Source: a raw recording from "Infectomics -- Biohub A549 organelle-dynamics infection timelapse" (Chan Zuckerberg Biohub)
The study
Live A549 human lung adenocarcinoma cells carrying fluorescent reporters are filmed on a combined label-free and light-sheet microscope, uninfected or infected with virus. With this marker there are 9 uninfected fields (well A1) and 45 dengue fields (five wells).

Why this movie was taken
It is one field of many in a systematic collection, not chosen for what it shows, and may be uneventful. Cells in well A3 received dengue virus at MOI 5. Left: fluorescence, green = G3BP1 (cytosolic; gathers in stress granules), magenta = pAL40, a viral infection reporter. The record does not explain pAL40; from general knowledge, sensors of this kind are anchored in the endoplasmic reticulum and move into the nucleus once cut by the viral protease. Right: label-free phase of the same field, one plane. 67 frames, 30 min apart, 5 to 38 h after infection (taking the archive's 'hours post perturbation' as the first frame); 0.227 µm per pixel. Fluorescence is a projection that may not span the cells' whole depth, with fixed contrast and gamma 0.7; bright parts can saturate. Bleaching, drift and focus are uncorrected.

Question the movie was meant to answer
Do the distribution of G3BP1, the location of the infection reporter, and the cells' shape and number change over this period, and if so when and in which cells?

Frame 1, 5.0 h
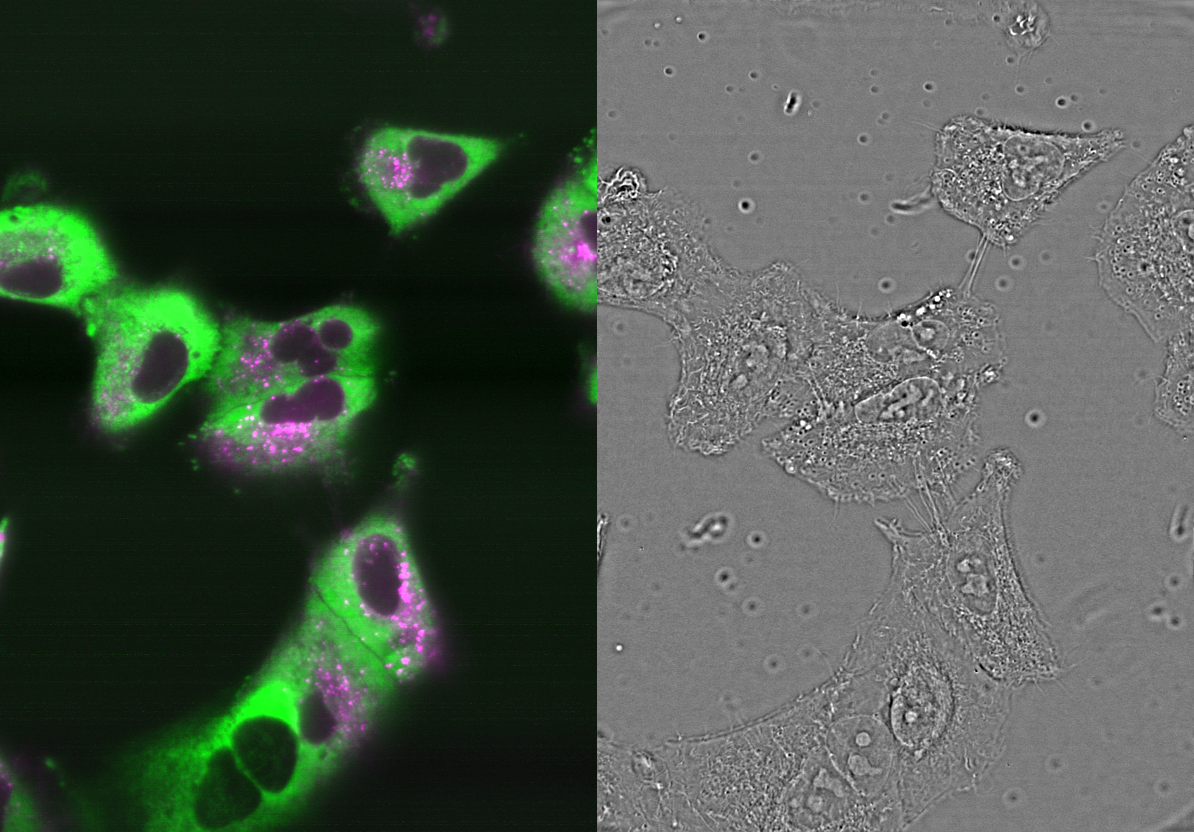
These A549 lung epithelial cells are running ordinary translation. G3BP1, an RNA-binding protein, is dispersed through their cytosol; when stress stalls initiation, it normally condenses with released mRNAs into stress granules. Dengue, a positive-strand RNA virus, translates its genome into a polyprotein at the ER, where NS2B-NS3 protease helps cut it and remodelled membranes house replication. In other work dengue often limits granule assembly, so infection need not produce G3BP1 foci. The experiment asks whether G3BP1 condenses, and whether pAL40 reaches the nucleus, as a protease-released sensor should.

At 5 h neither response is evident. G3BP1 is smooth and largely excluded from nuclei, and its level differs between cells, probably through uneven reporter expression. pAL40 forms bright puncta beside the nucleus, but a fainter pool spreads through the cytoplasm as a mesh and rims each nucleus, as expected of a sensor anchored in the ER; the puncta may be sensor held in lysosomes. The nuclei themselves are dim, as they are in uninfected cells. The G3BP1-bright cell with two adjacent nuclear profiles carries almost no pAL40 anywhere, so it lacks usable sensor and its infection cannot be reported. Phase shows flat, attached cells with distinct nucleoli and thin strands linking neighbours. Viral entry may already have occurred, but nothing here identifies which cells are infected.

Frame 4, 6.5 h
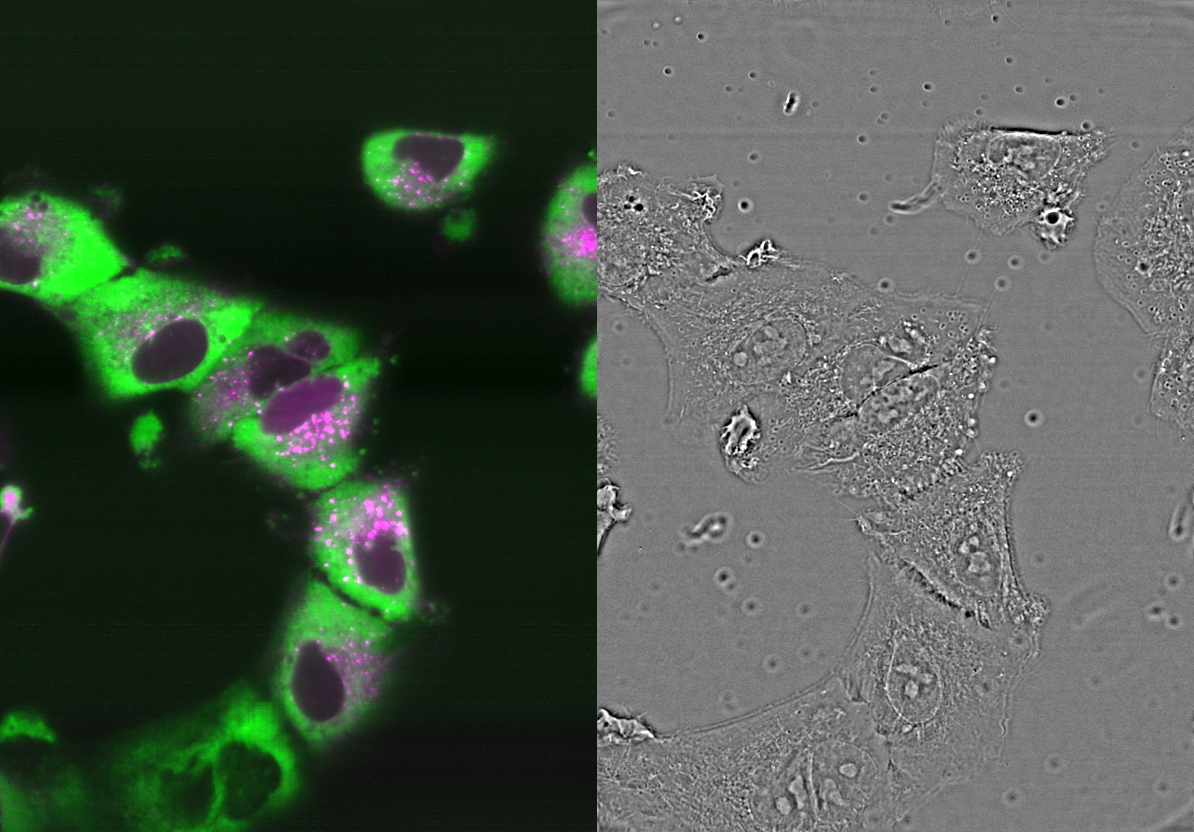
One cell may be starting to release its sensor. In the cell with the elongated nucleus in the central pair, diffuse pAL40 rises stepwise through the nucleus between 5 and 6.5 h, while the lobed nucleus beside it stays near its earlier faint level. That contrast makes general baseline haze a weaker explanation for this cell. Early NS2B-NS3 cleavage is possible, but 6.5 h is early for dengue, and pAL40 puncta packed around the nucleus could add out-of-focus signal; a continued rise would favour cleavage.

G3BP1 stays dispersed in the cell bodies, with no convincing stress granules. The larger G3BP1-filled patches at cell edges match ruffled or blebbing protrusions in phase, so they are probably cytosol-filled membrane rather than condensates. The cells remain motile: the cell below the pair closes its gap with them, and its puncta shift around the nucleus. The binucleate-looking cell dims in G3BP1, perhaps from spreading or a focal change.

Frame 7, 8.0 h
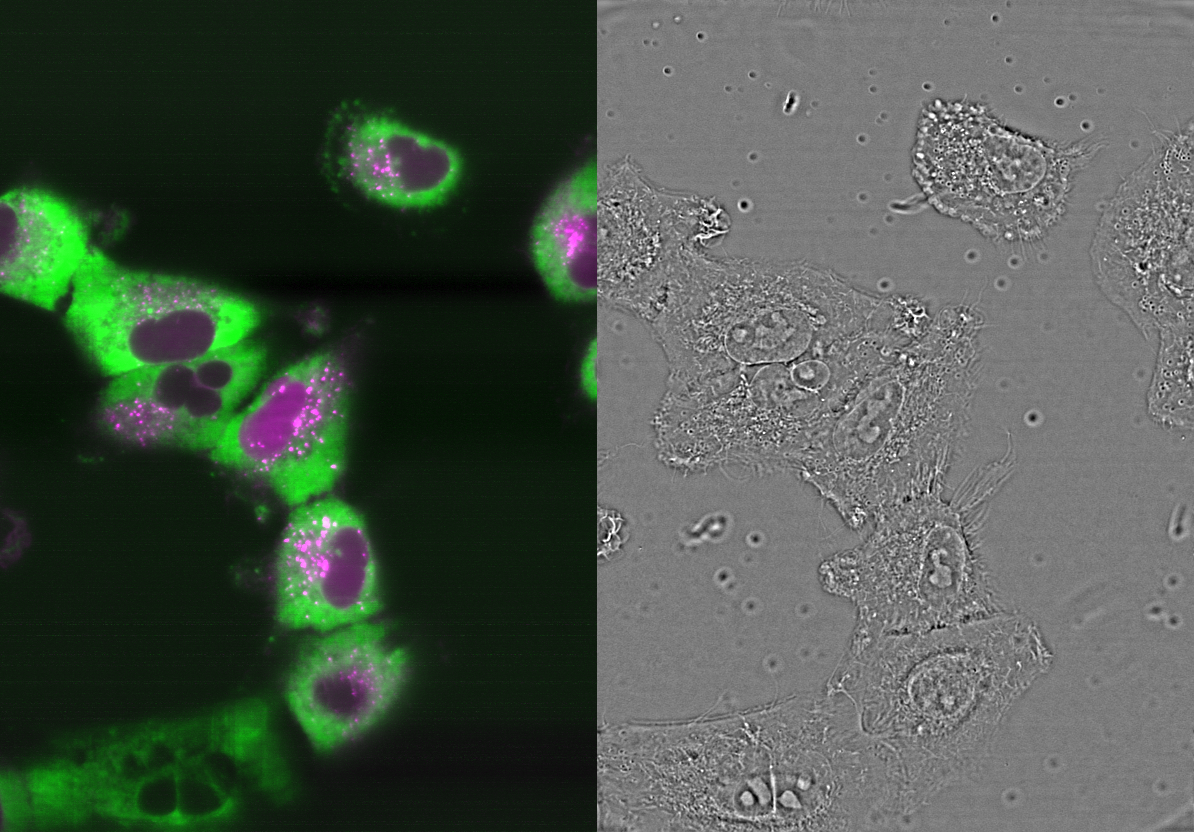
Sensor release now looks real in the cell with the elongated nucleus. Its nuclear pAL40 keeps climbing through 8 h, even as its puncta loosen from a dense cluster beside the nucleus and spread through the cytoplasm. Glare from packed puncta is therefore a weaker explanation, and NS2B-NS3 cleavage, with the freed fragment imported and retained, a stronger one. In other work a comparable ER-anchored dengue sensor begins entering nuclei at about 8 h (PMC9640912), and nuclei in uninfected fields of this collection show no such progressive rise, which argues against routine spontaneous release.

The neighbour below may be following: its nucleus brightens from about 7.5 h, more modestly, with puncta still crowded around it. The lobed-nucleus cell stays dark despite having its own puncta, so the response is cell by cell, perhaps reflecting when each cell began making viral protease.

G3BP1 remains dispersed, with no sustained granules, so any early viral translation is not visibly triggering a stress-granule response. The cells still migrate: the central pair separates, and the cell below leaves retraction fibres behind as its edge withdraws. None visibly rounds up or dies.

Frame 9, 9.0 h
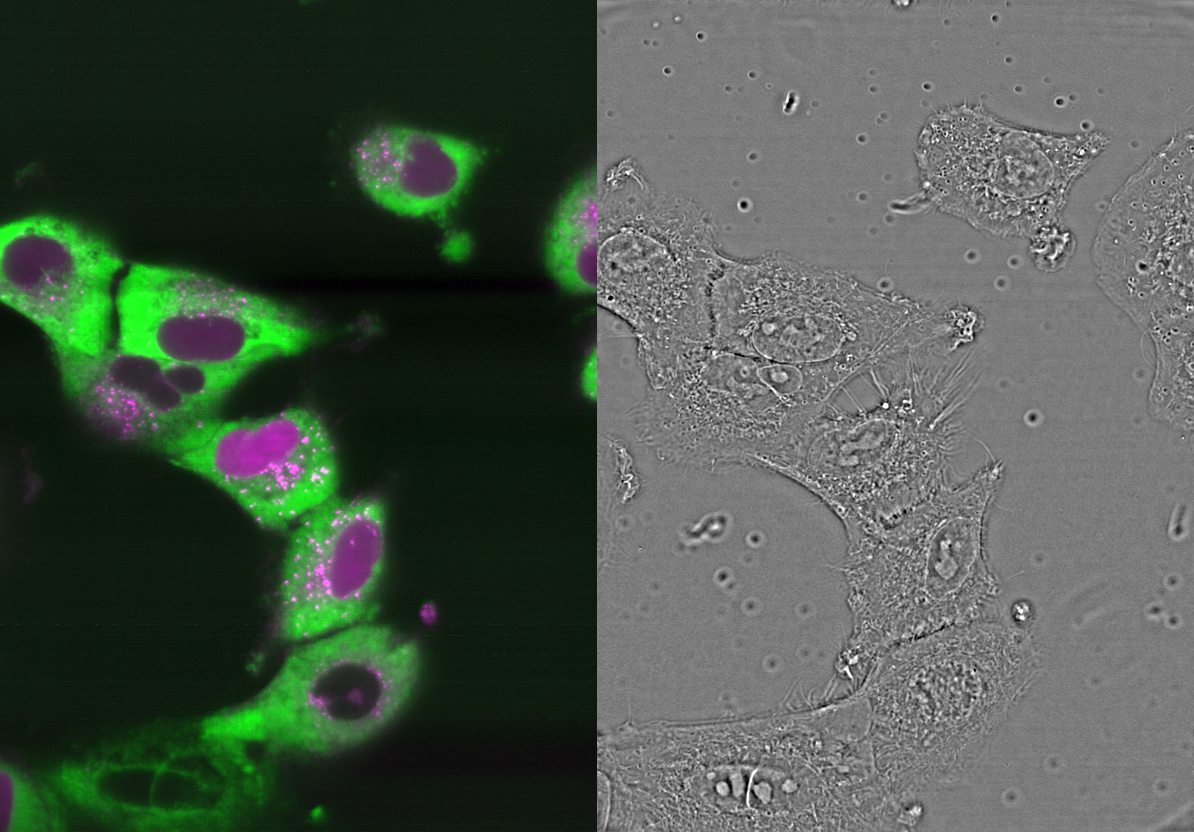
The second cell now strengthens the case for sensor release. The neighbour below the elongated-nucleus cell gains diffuse nuclear pAL40 from 8 to 9 h, while its large perinuclear puncta break up or disperse into smaller scattered ones. As in the first cell, nuclear signal rises as the crowding beside the nucleus eases, which argues against glare. Cleavage followed by import is a good explanation, though the puncta themselves need not be the source.

Release is not confined to these two. The isolated cell's nuclear pAL40, flat until about 7.5 h, is roughly 40% above its starting level by 9 h, and the upper elongated cell's nucleus climbs similarly, so these cells probably began making protease slightly later. The first cell's nucleus brightens further but more modestly. The lobed nucleus stays dark, and the lowest cell in the chain shows pAL40 only as spots over or within a dim, granular nucleus, perhaps condensing for prophase.

G3BP1 remains dispersed in the responding cells. The isolated cell withdraws its blebbed edge and extends a G3BP1-containing ruffle elsewhere, consistent with repolarisation. The elongated-nucleus cell draws away from its upper neighbours, leaving thin fibres across the gap; motility persists and no cell rounds up.

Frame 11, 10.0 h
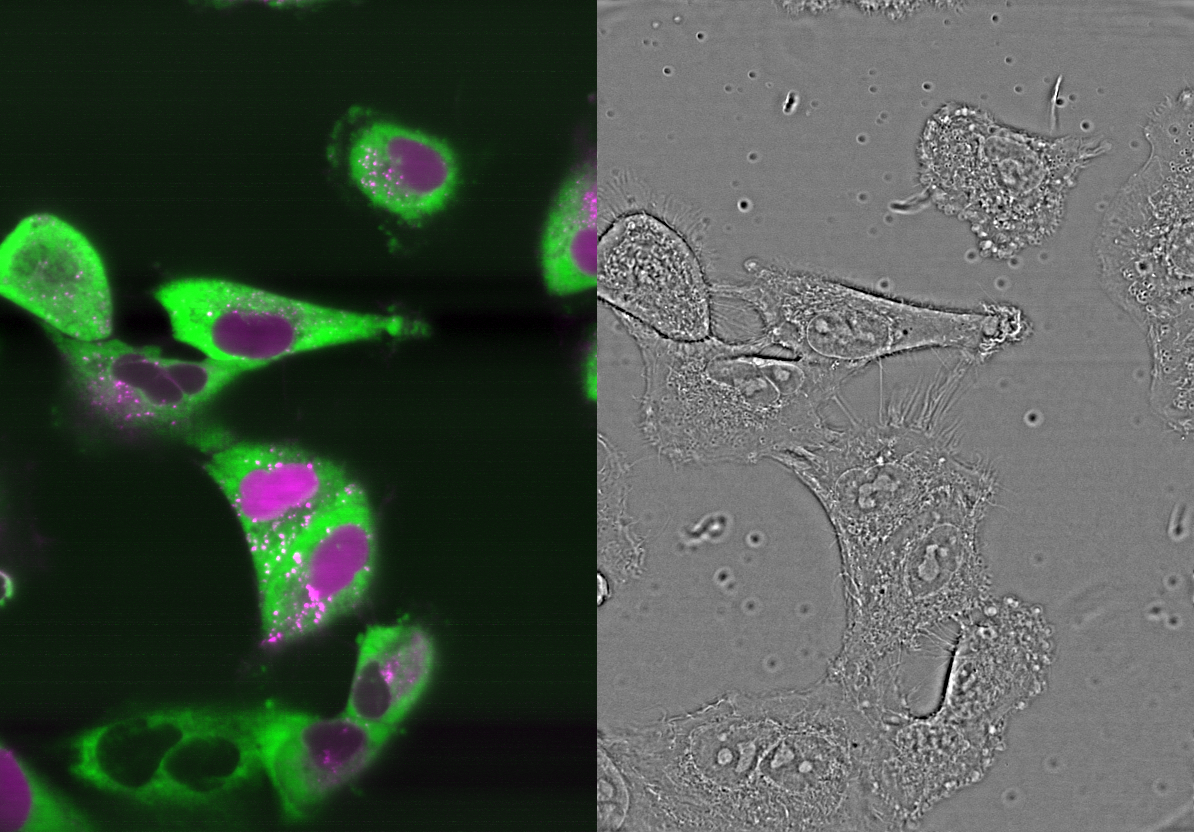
Cell division now enters the picture. The lowest cell in the chain rounds up by 9.5 h, and G3BP1 spreads through nearly all of it, as expected when the nuclear envelope breaks down. By 10 h two adjoining cells with separate, G3BP1-excluding nuclei occupy its place, respreading with blebbed edges, so it has very probably divided. Its granular nucleus at 9 h fits prophase. The cell beside the upper pair appears to follow at 10 h: it rounds over retraction fibres and loses its G3BP1-free nucleus, more likely mitosis than death.

Mitosis complicates pAL40, because envelope breakdown lets nuclear sensor mix with cytoplasm; loss of nuclear signal here need not mean less cleavage. The two strongest responders stay in interphase and keep strong nuclear pAL40, with the first brightening slightly, while the isolated and upper elongated cells continue their slower rise. The strong responders press together, and G3BP1 remains dispersed without evident granules. Infection has not visibly stopped division in this field, though the dividing cells' infection status is unknown.

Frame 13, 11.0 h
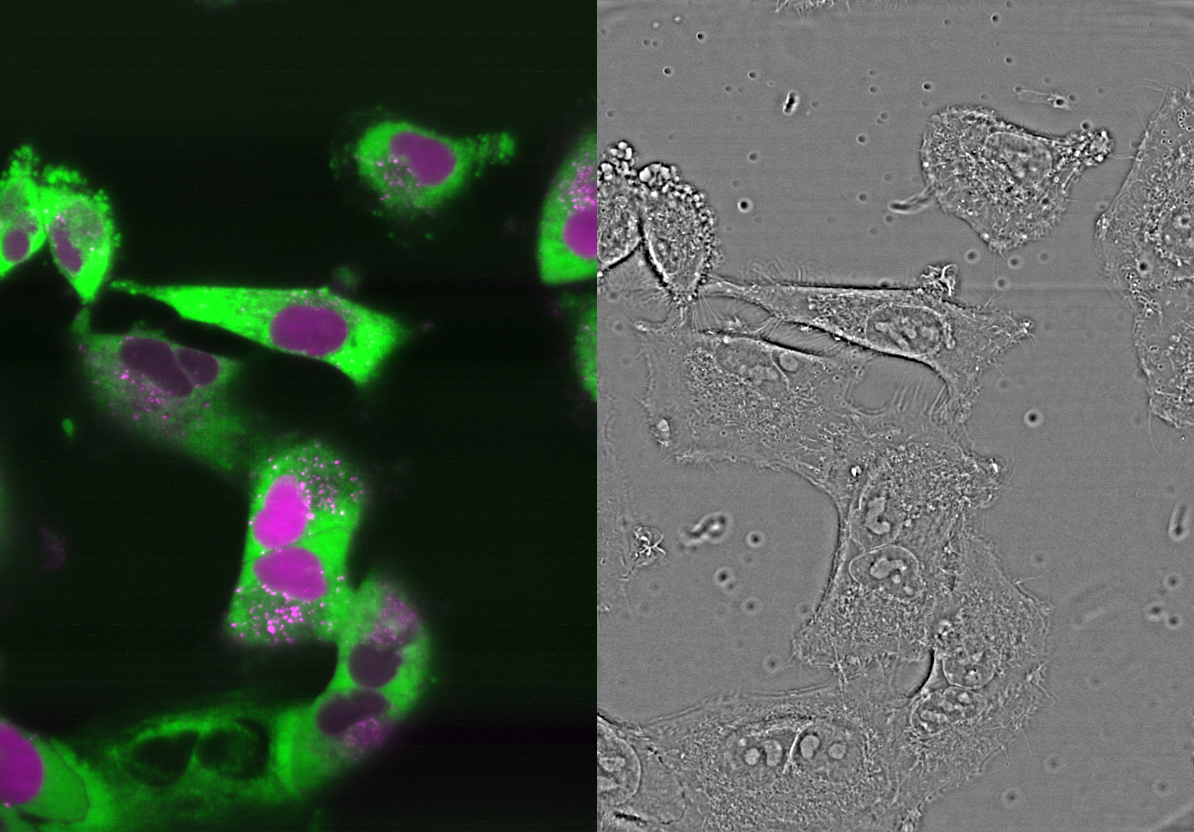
The rounded cell beside the upper pair completes division, confirming mitosis rather than death. A cleavage furrow pinches it by 10.5 h, with blebs at both poles where cortical tension is probably being relieved. By 11 h two daughters have rebuilt small nuclei that exclude G3BP1 and already hold modest pAL40. That signal could be sensor freed before division and re-imported, or sensor trapped as the envelopes reformed, so it does not by itself show infection. The earlier daughters flatten and settle, yet their nuclei stay dim while pAL40 clusters in the cytoplasm on opposite sides; division alone therefore does not leave a bright nucleus.

In the second responding cell, nuclear pAL40 climbs again between 10.5 and 11 h, approaching the first cell's level, consistent with continuing cleavage and import. The isolated cell, which has not divided, now holds about twice its 5 h nuclear signal, and the upper elongated cell has risen too. The lobed-nucleus cell remains low. G3BP1 stays dispersed without evident stress granules, even in the strongest responders. The upper elongated cell broadens its far end and thins its rear into a tail, consistent with migration.

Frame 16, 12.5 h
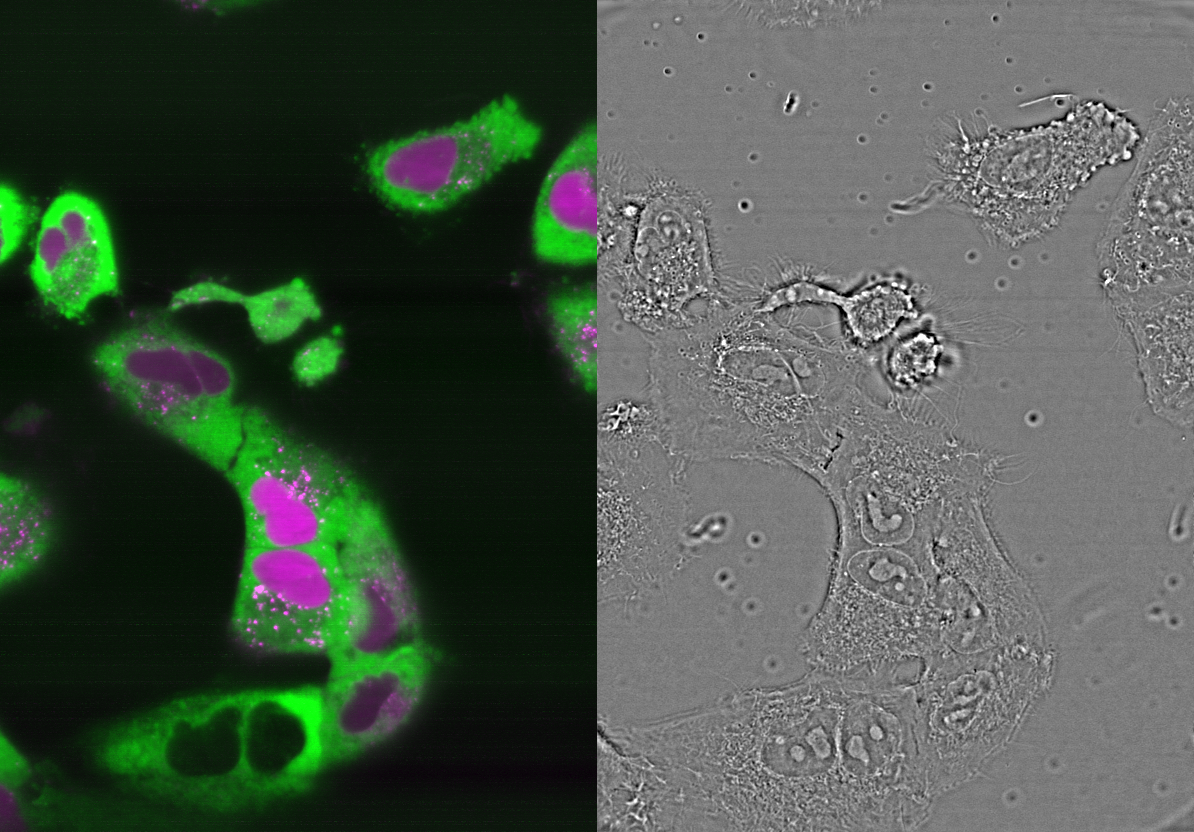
A third cell, the upper elongated one, appears to divide. Its rear thins into a tail by 11.5 h, and by 12 h its body rounds and G3BP1 enters the nuclear area while nuclear pAL40 disperses, as expected when the envelope breaks down. At 12.5 h two blebbing bodies sit among retraction fibres. Mitosis fits this order best, but the bodies are small and one keeps the tail, so apoptotic fragmentation remains possible until nuclei reform. The tail I attributed to migration may partly reflect pre-mitotic retraction.

The earlier upper daughters flatten and lose most blebs; the fully visible one has a two-lobed nucleus, perhaps from imperfect gathering of chromosomes as its envelope reformed. Both responders keep intense nuclear pAL40, the second now nearly matching the first, so freed sensor is retained. The lobed-nucleus cell and the lower daughters brighten only slightly. The lower binucleate-looking cell gains G3BP1 signal, probably by thickening or a focal change, yet its nuclei lack pAL40. No convincing stress granules form.

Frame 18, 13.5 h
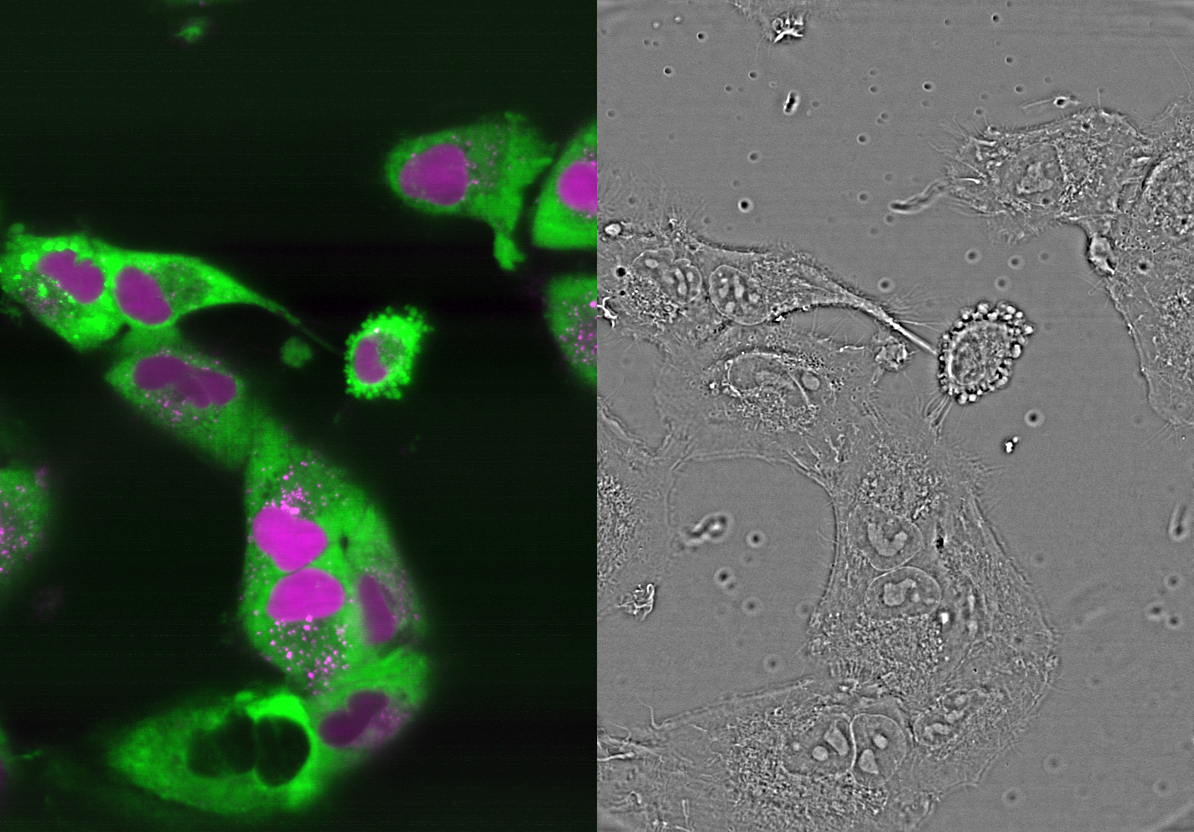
The upper elongated cell did divide: by 13 h both small bodies have become cells with nuclei that exclude G3BP1 and again hold pAL40, so apoptotic fragmentation is ruled out. Signal that was dispersed at 12.5 h returns to both nuclei within 30 minutes, fitting re-import of already freed sensor more easily than a burst of new cleavage.

The sisters then behave differently. One spreads toward the earlier two-lobed daughter and meets it, trailing a thin G3BP1-containing strand toward its sister, probably an intercellular bridge not yet severed. The other elongates at 13 h but is rounder and covered in blebs at 13.5 h, perhaps from cortical contraction with poor adhesion; its intact nucleus argues against overt death so far.

The two-lobed daughter gains compact, bright G3BP1 bodies at 13.5 h. Most sit inside the cell, packed along its nucleus, and they range from small to large, so they are probably stress granules, the first in this field, formed as translation initiation stalls; a few at its edge could be blebs. G3BP1 stays dispersed in the strong responders, whose nuclear pAL40 holds.

